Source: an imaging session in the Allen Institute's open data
# A motor cortex neuron that fell quiet when its activity began to earn water

A thirsty mouse was offered water for activating one neuron in its motor cortex. The neuron had been busy while the mouse rested, and its large calcium signals nearly stopped when the task began. It regained its resting rate only in the last few minutes, after the mouse had begun to lose interest in drinking. Seen from the first trial onward, that rise looks like learning. Seen against the rest period, it may be only a recovery.

The mouse was rewarded on most trials anyway, largely because noise in the neuron's signal could move the water spout. The surrounding cells followed the animal's licking, and light pulses aimed at single cells revealed a faint dimming of their presumed neighbours. All measurements here come from one session in one mouse.

## The circuit and the experiment

The upper layers of motor cortex combine sensory and movement-related input and pass it to the deeper neurons that project to the brainstem and spinal cord. Their excitatory cells connect sparsely to one another and share a dense network of inhibitory cells. A brain–computer interface gives one of these cells a known job. In published work with this task, the chosen "conditioned" neuron typically became more active within tens of trials, while most of its neighbours changed little (Daie and colleagues, 2026, bioRxiv preprint).

Here 132 hand-picked cells were imaged 120 µm deep in primary motor cortex, near the top of layer 2/3, in a nine-month-old male. The Ai230 mouse line pairs a calcium indicator, XCaMP-G, which brightens when a cell fires, with ChRmine, a channel that lets light excite the cell. The records do not establish which cell types were labelled or how much training the mouse had received.

The session had four parts: 26 minutes of light pulses aimed at 100 of the cells, one at a time; 7 minutes of rest; 20 minutes of the task; and 21 more minutes of pulses. The conditioned neuron was not a light target and was not recorded in the first part. Each of the 105 trials began with the spout withdrawing and a tone. The spout then stepped toward the mouse whenever the neuron's fluorescence exceeded a fixed threshold, faster for larger signals. Thirteen steps within 10 seconds brought it to the drinking position, where a lick released water. The neuron then had to fall briefly below threshold before the next trial could start.

## The neuron fell quiet in the task meant to recruit it

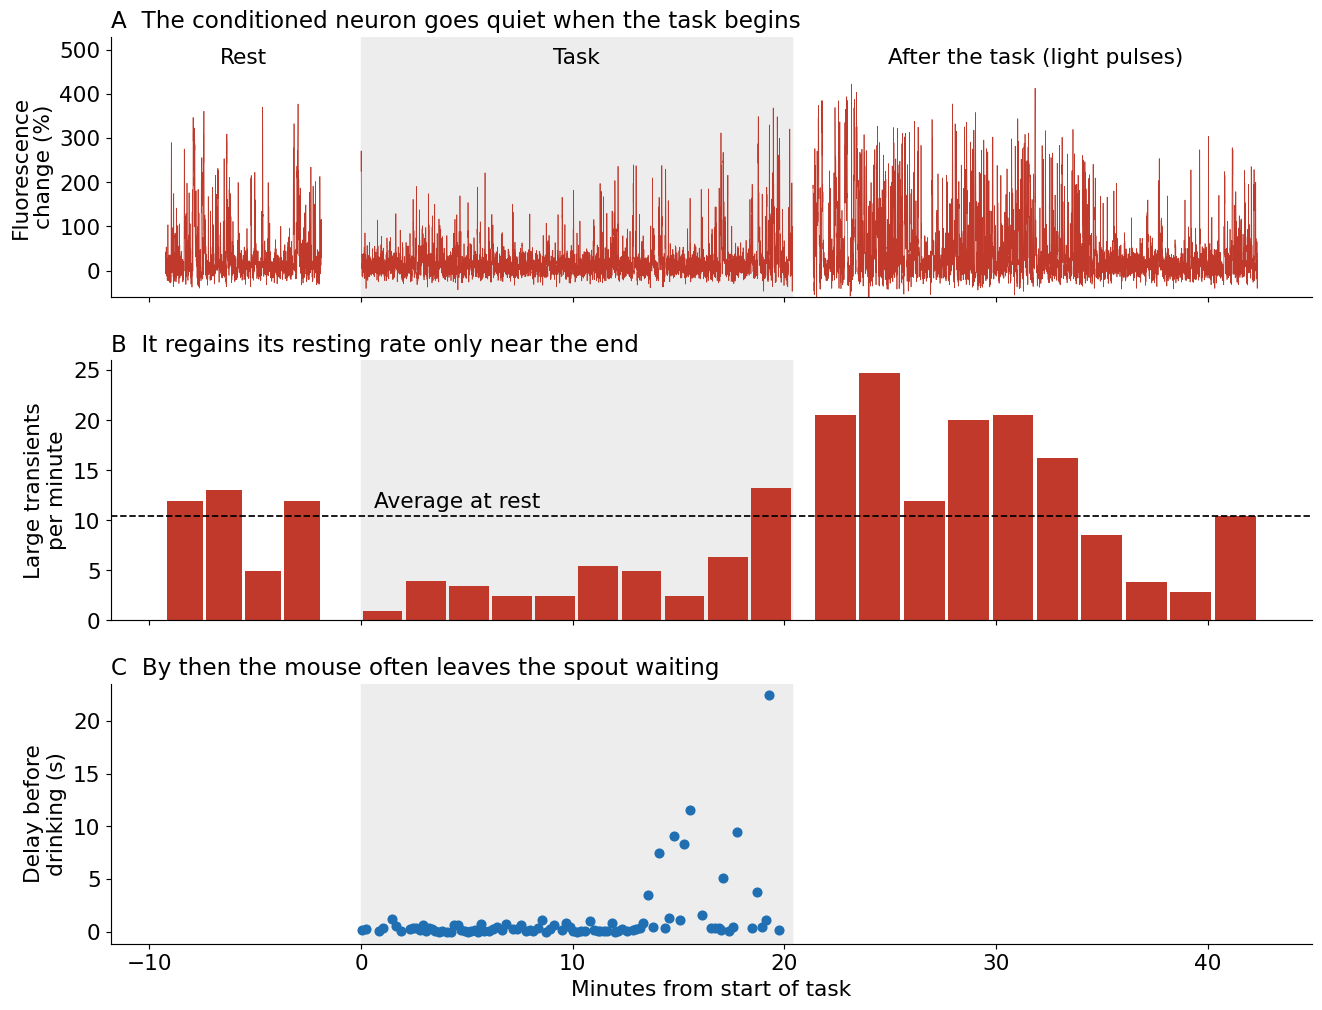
At rest, the conditioned neuron produced 10.4 large calcium transients per minute, counting events that roughly doubled its fluorescence. In the first 12 trials, lasting 141 seconds, it began only two. It averaged 2.8 per minute over the first third of the trials and 3.2 over the middle third. Over the whole task it ran at less than half its resting rate. With smaller events included the fall was milder, from 15 to 8 per minute.

This was the steepest early fall of any recorded cell. The median cell did not change, although most had few large transients to lose. The cell had not simply left the focal plane, because a large transient was under way in the task's first frames. A cell chosen for being active might also look quieter later by chance. But this one produced 14.0 transients per minute after the task, in a period that played no part in its selection. The choice may still matter, since the published protocol favours active cells that the task does not already drive strongly.

The likely explanation is that the neuron's input depends on the animal's state. Waiting attentively for water may withdraw excitation from it, or recruit inhibitory cells that hold it down. That mechanism is a guess. The measured point is that this neuron's activity at rest was a poor guide to what it would supply once it mattered.

## It recovered minutes after the mouse began to lose interest

The neuron reached 7.1 transients per minute in the last third of the trials and 10.3 in the last 15 trials, matching its resting rate. Only six other cells showed a larger proportional rise from the first third to the last.

The mouse had changed too. In the first 75 trials it licked a median of 0.18 seconds after the spout arrived, and never waited more than 2 seconds. In the last 30 trials the median delay was 1.1 seconds, nine rewards were collected only after 3.5 to 22 seconds, and the last was left uncollected. Licking ahead of the spout's arrival fell from 40% of successful trials to 8%. Satiety is the simplest explanation, though fatigue could look the same.

The neuron's extra activity was also poorly timed for earning water. In the first third it produced 3.5 transients per minute while the spout was approaching and 1.4 at other times. In the last third those rates were 6.2 and 8.0, or about equal without the two trials with the longest waits. Most of the added transients came when they could no longer speed the reward.

Release from task-related suppression would fit, but the neuron did not track the mouse's interest closely. In trials 76 to 90, which held five of the long delays, it still produced only 4 transients per minute. Across all trials its rate was unrelated to the delay, with a rank correlation of −0.02.

After the task it overshot its resting rate, running at 19 per minute for 13 minutes before dropping to 5.6. A temporary increase in excitability could explain the overshoot. But the drop was abrupt, and it came as brain motion doubled for about four minutes, suggesting that the mouse had become restless. The neuron could evidently fall quiet with no task at all. Reinforcement may have contributed to its rise, but this session cannot separate it from a change of state.

## A quiet neuron could still bring the spout in

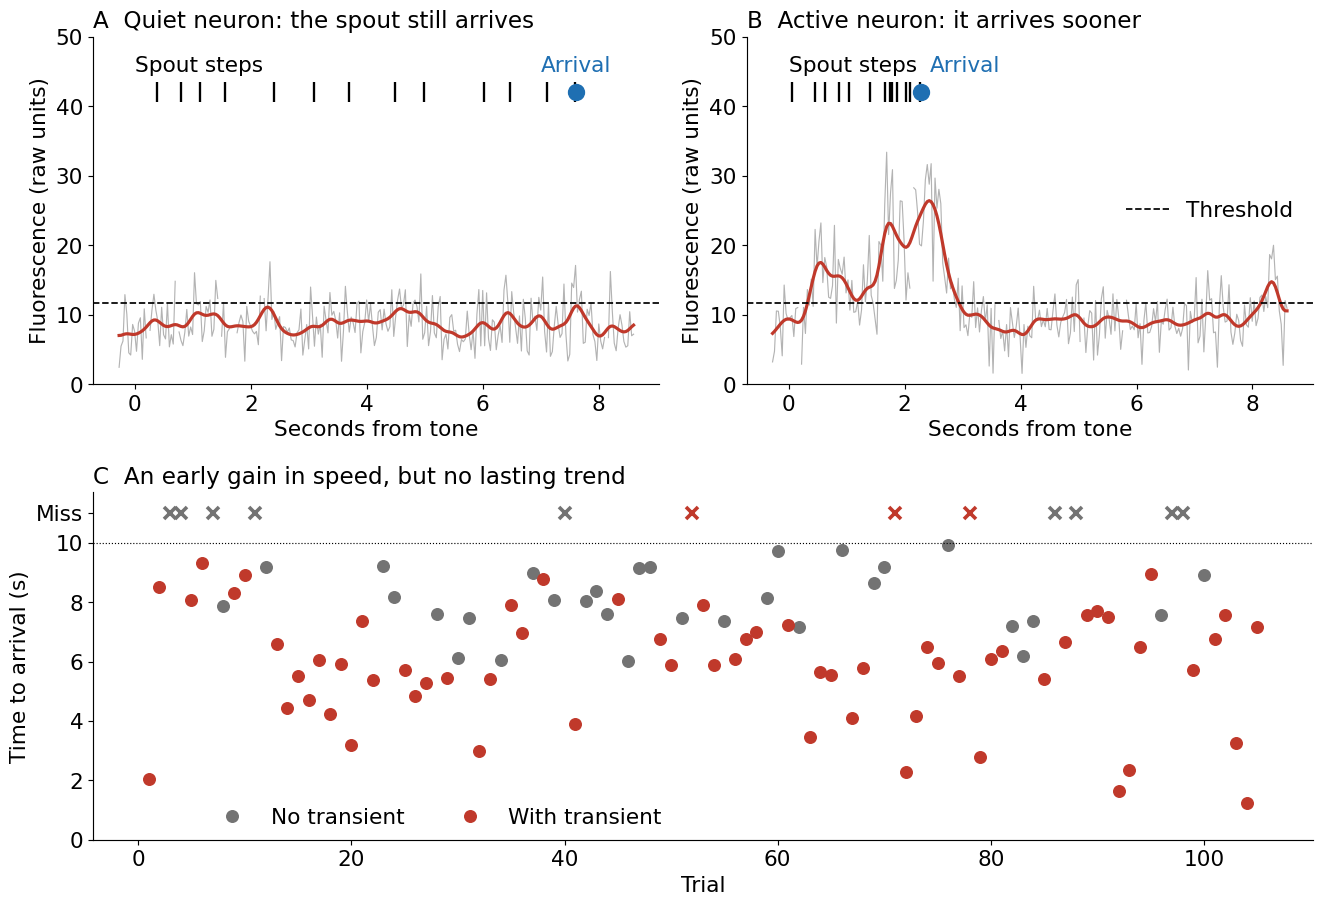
The conditioned neuron really did control the spout. Its fluorescence peaked about 0.08 seconds before each step, consistently throughout the session, and no other cell came close to that relationship. Across trials, its signal above threshold predicted spout speed with a correlation of 0.97.

But the cell was dim, and the threshold lay within its frame-to-frame noise, shown in grey in the upper panels. A low threshold is part of the design, since the published protocol sets it at the cell's median resting fluorescence. Away from any detectable transient, 17% of frames still crossed it. The spout then crept forward at about 1.45 steps per second, slightly faster than the 1.3 needed to succeed. Around transients it averaged 4.1 steps per second. Two thirds of all approach steps occurred with no transient nearby, even when smaller events were counted.

The spout arrived on 93 of 105 trials. It arrived on 30 of the 39 trials with no detectable transient, taking a median of 8.0 seconds. With a transient it arrived on 63 of 66 trials, taking 5.9 seconds. Isolated spikes may be hidden in the quiet stretches, but most of the fluctuation there was unrelated from one frame to the next, as photon noise would be.

Performance did improve early. Counting misses as 10 seconds, median arrival time fell from about 9 seconds in the first 12 trials to 5.7 seconds in the next 23, and the neuron's transients became more frequent. That could be rapid learning. It also coincided with a small shift in focus and an 8% rise in the cell's baseline brightness, which would itself speed the spout. The gain partly faded, and there was no trend over the whole session.

A transient therefore bought about two seconds on a reward that usually came regardless. That is probably a weak teaching signal, and it may be why the mouse never drove this cell above its resting level for long.

## The strongest local activity followed licking

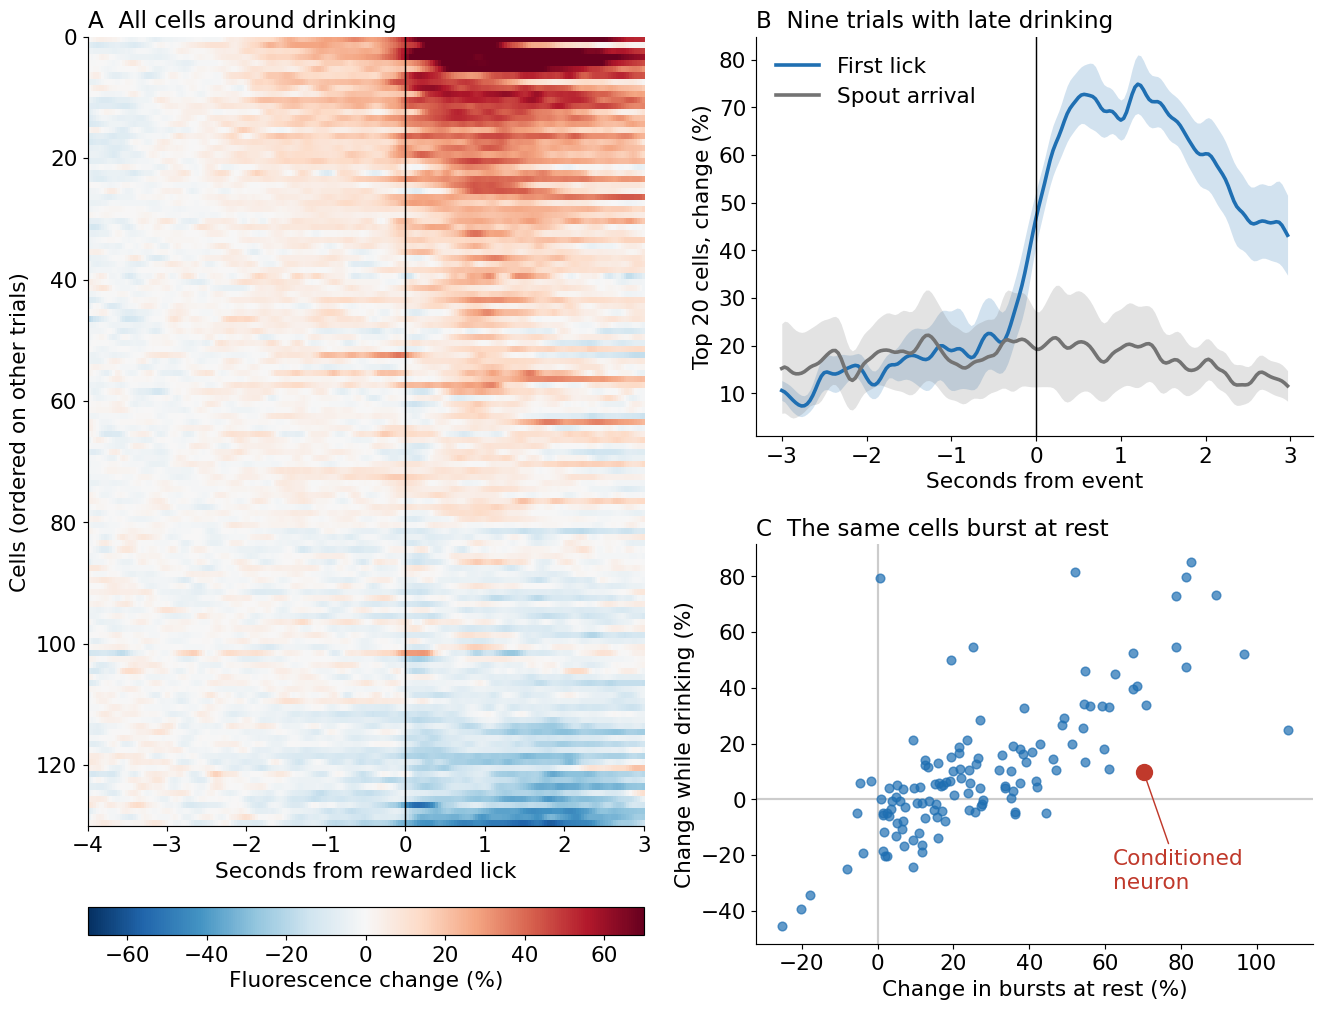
The rest of the circuit was far from quiet. Of 130 cells with usable task signals, 73 brightened during drinking and 30 dimmed, relative to a few seconds earlier and beyond what time-shifted records produced. Twenty-two brightened by more than 30%, and the strongest by 85%.

The late, unhurried trials separate events that normally coincide. Take the 20 cells that responded most on promptly collected rewards. On the nine delayed trials, their fluorescence rose by 1% of baseline when the spout arrived and by 51% when the mouse finally licked. It rose on all nine, and about half of the rise was complete by the time the tongue touched the spout. The same cells rose by 56% in 12 licking bouts that brought no water for at least a second, as much as they did for rewarded licks, although water soon followed ten of those bouts.

These cells therefore appear to follow the act of licking, or the posture and face movements that go with it. Their anticipation faded along with the mouse's. In the second before the spout arrived they rose by 29% during the first 75 trials, but only by 8% afterward.

Much the same pattern appeared with no task at all. Nine population bursts, lasting up to 7 seconds, filled 8% of the rest period. Cells that brightened most in these bursts tended to brighten most during drinking, with a rank correlation of 0.73. The brain moved about three times as much during the bursts, so they were probably bouts of fidgeting or grooming. A shared movement-related input is the likely source of both patterns. The conditioned neuron brightened by 70% on average in the bursts, though it sat out about a third of them, and changed by only about 10% during drinking. Brief movements thus did not silence it, although prolonged restlessness may have.

Movement can also distort fluorescence, and the brain shifted by an estimated micrometre at each drink. That is unlikely to explain the largest responses, since a sustained change of focus, larger than the one that accompanied drinking, left the median baseline of those 20 cells unchanged. Weaker responses are less secure, and the shift in focus alone predicts about a third of the dimming. After discounting brain motion and the signal shared across the field, 38 cells still brightened and 26 of the 30 still dimmed. This correction also removes real activity that accompanies movement.

## Trial starts brightened the field, and cells kept their drinking preferences

The start of each trial produced a separate, brief response. Eighty-one cells brightened, by a median of 10%, peaking within about 0.2 seconds of the tone. The spout withdrew just before the tone, so sound, whisker touch or an orienting movement could each be responsible. Much of this response was common to the whole field and may come from the surrounding mesh of axons and dendrites. Only 27 cells still brightened after the correction for motion and shared signal.

Differences between cells at trial start partly reflected the previous drink, whose signal was still fading. The 20 licking cells rose by 15% at starts that followed a miss, but fell by 3% at those that followed a reward. Across cells, responses to the two kinds of start correlated at only 0.26.

Drinking preferences largely survived the mouse's change of state. Across cells, responses in the two halves of the task correlated at 0.88. Of 60 cells clearly modulated in the first half, 59 kept the same sign in the second. With motion and shared signal discounted within each half, the halves correlated at 0.78, against 0.92 for alternate trials. Stable inputs whose strength varies with engagement would give this modest drift, but so could changing movements or the 5 µm that the tissue slid during the task.

Only eight cells responded to neither event. About a third had no response left after the correction, meaning none distinguishable from movement and the field as a whole. The 35 light targets among them responded to light as strongly as the other targets did, with median increases of 79% and 69%, so they were capable of large signals.

## Light aimed at one cell dimmed its presumed neighbours

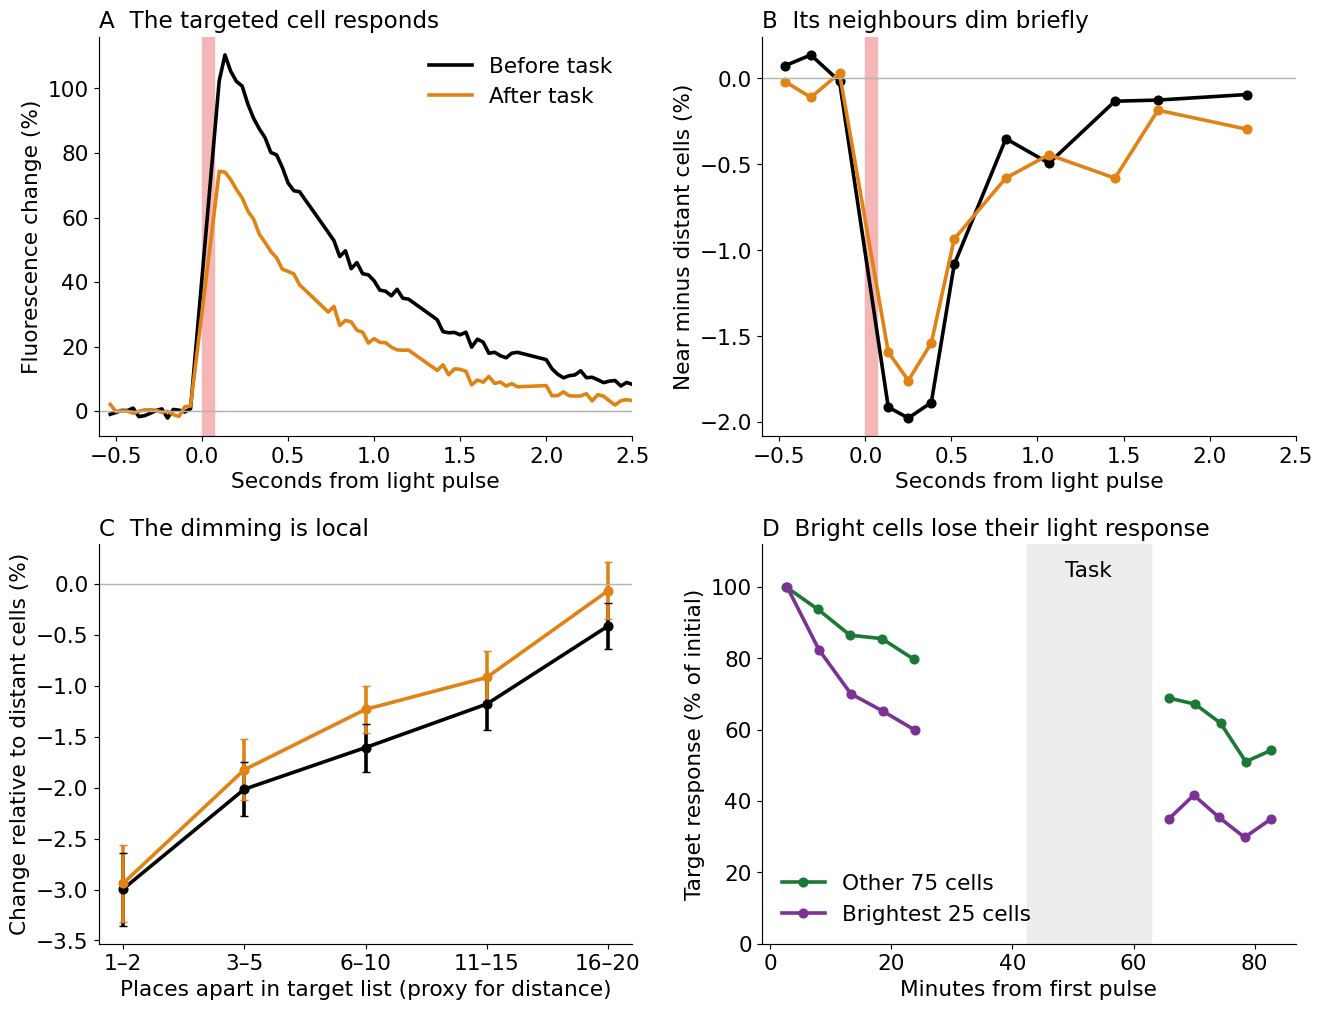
Before the task, virtually all 100 targeted cells responded to their own light pulses. The median increase was 75% over the following few tenths of a second, and the signal decayed with a time constant of about 0.9 seconds.

Strong excitation almost never spread. Only 18 of 9,900 possible target-to-cell pairings showed a reliable increase, although increases below about 20% would usually have been missed. Cell positions were unavailable, but order in the target list appears to follow position: 16 of those 18 pairings were within six places of each other, against 12% of all pairings. Their responses were large, with a median of 50%, so stray light on an adjacent cell is a more likely cause than a synapse.

The usual effect on nearby cells was negative. Cells within ten places of the target dimmed by 1.4% relative to distant cells. Leaving the excited pairings aside, they dimmed by 2.0%, more than ten times the scatter expected by chance. This dimming reached 3% for the closest cells, faded by about 20 places, and had mostly recovered within a second. It appeared around 87 of the 100 targets. After the task it was 1.7% and appeared around 79.

The natural explanation is that a stimulated cell suppresses those around it, by recruiting inhibitory interneurons or by being one itself. Stimulating single excitatory cells produces a narrow excitatory centre and a diffuse suppressive surround in auditory and parietal cortex (Khoury, Ferrone and Runyan, 2025, Journal of Neuroscience).

Two results argue against so simple an account here. The dimming did not grow reliably with the target's response, or with how active the neighbour had just been. More strikingly, 16 targets lost over two thirds of their own light response between the blocks, yet their neighbours dimmed by 1.8% both times. The dimming followed where the light fell more closely than how strongly the target answered. The light may excite passing processes or unseen inhibitory cells, or have a local optical or thermal effect. Pulses aimed at empty tissue would help distinguish these possibilities.

There was no evidence that the task changed this pattern. Average dimming did not differ significantly between blocks, and pairs that were active together during the task did not gain influence over each other. No target measurably affected the conditioned neuron afterward. Daie and colleagues did find changes after learning, but they stimulated groups of ten cells and pooled many sessions. Small changes would be missed here.

## The brightest cells lost over half their response to light

The targets themselves changed a good deal. After the task, the median cell gave 64% of its earlier light response. The brightest quarter of cells kept only 42%, against 67% for the others, and included 11 of the 16 cells with the greatest losses. The decline was already under way in the first block, so it did not require the task. It did not reverse during 37 minutes without pulses, although imaging continued for most of that time.

These cells remained active. During natural population bursts, the worst affected cells kept 88% of their earlier signal, similar to the 83% kept by the others. The beam probably still hit them, since the flash it produced, which scaled with each target's brightness, was undiminished. General fading therefore explains part of the decline, but the severe loss was specific to light-driven activity. Lasting inactivation or bleaching of ChRmine is one guess. Imaging light is known to promote desensitisation of a different light-gated channel, C1V1, although ChRmine was expected to be less affected (Russell and colleagues, 2026, Neurophotonics). Why bright cells suffered most is unknown.

Light responses also varied from moment to moment. When the population was in its most active tenth, a pulse added about 23% less fluorescence than in quiet periods, and this held in both blocks. Inhibition during bursts could make cells harder to drive, but indicator saturation or movement away from the beam could do the same. No pupil measurements were available to test arousal directly.

Both of this session's conspicuous changes, a conditioned neuron growing more active and cells answering light differently after training, could be taken for learning. Yet the neuron was returning to a rate it had shown at rest, and the light responses had begun to fall before the first trial.

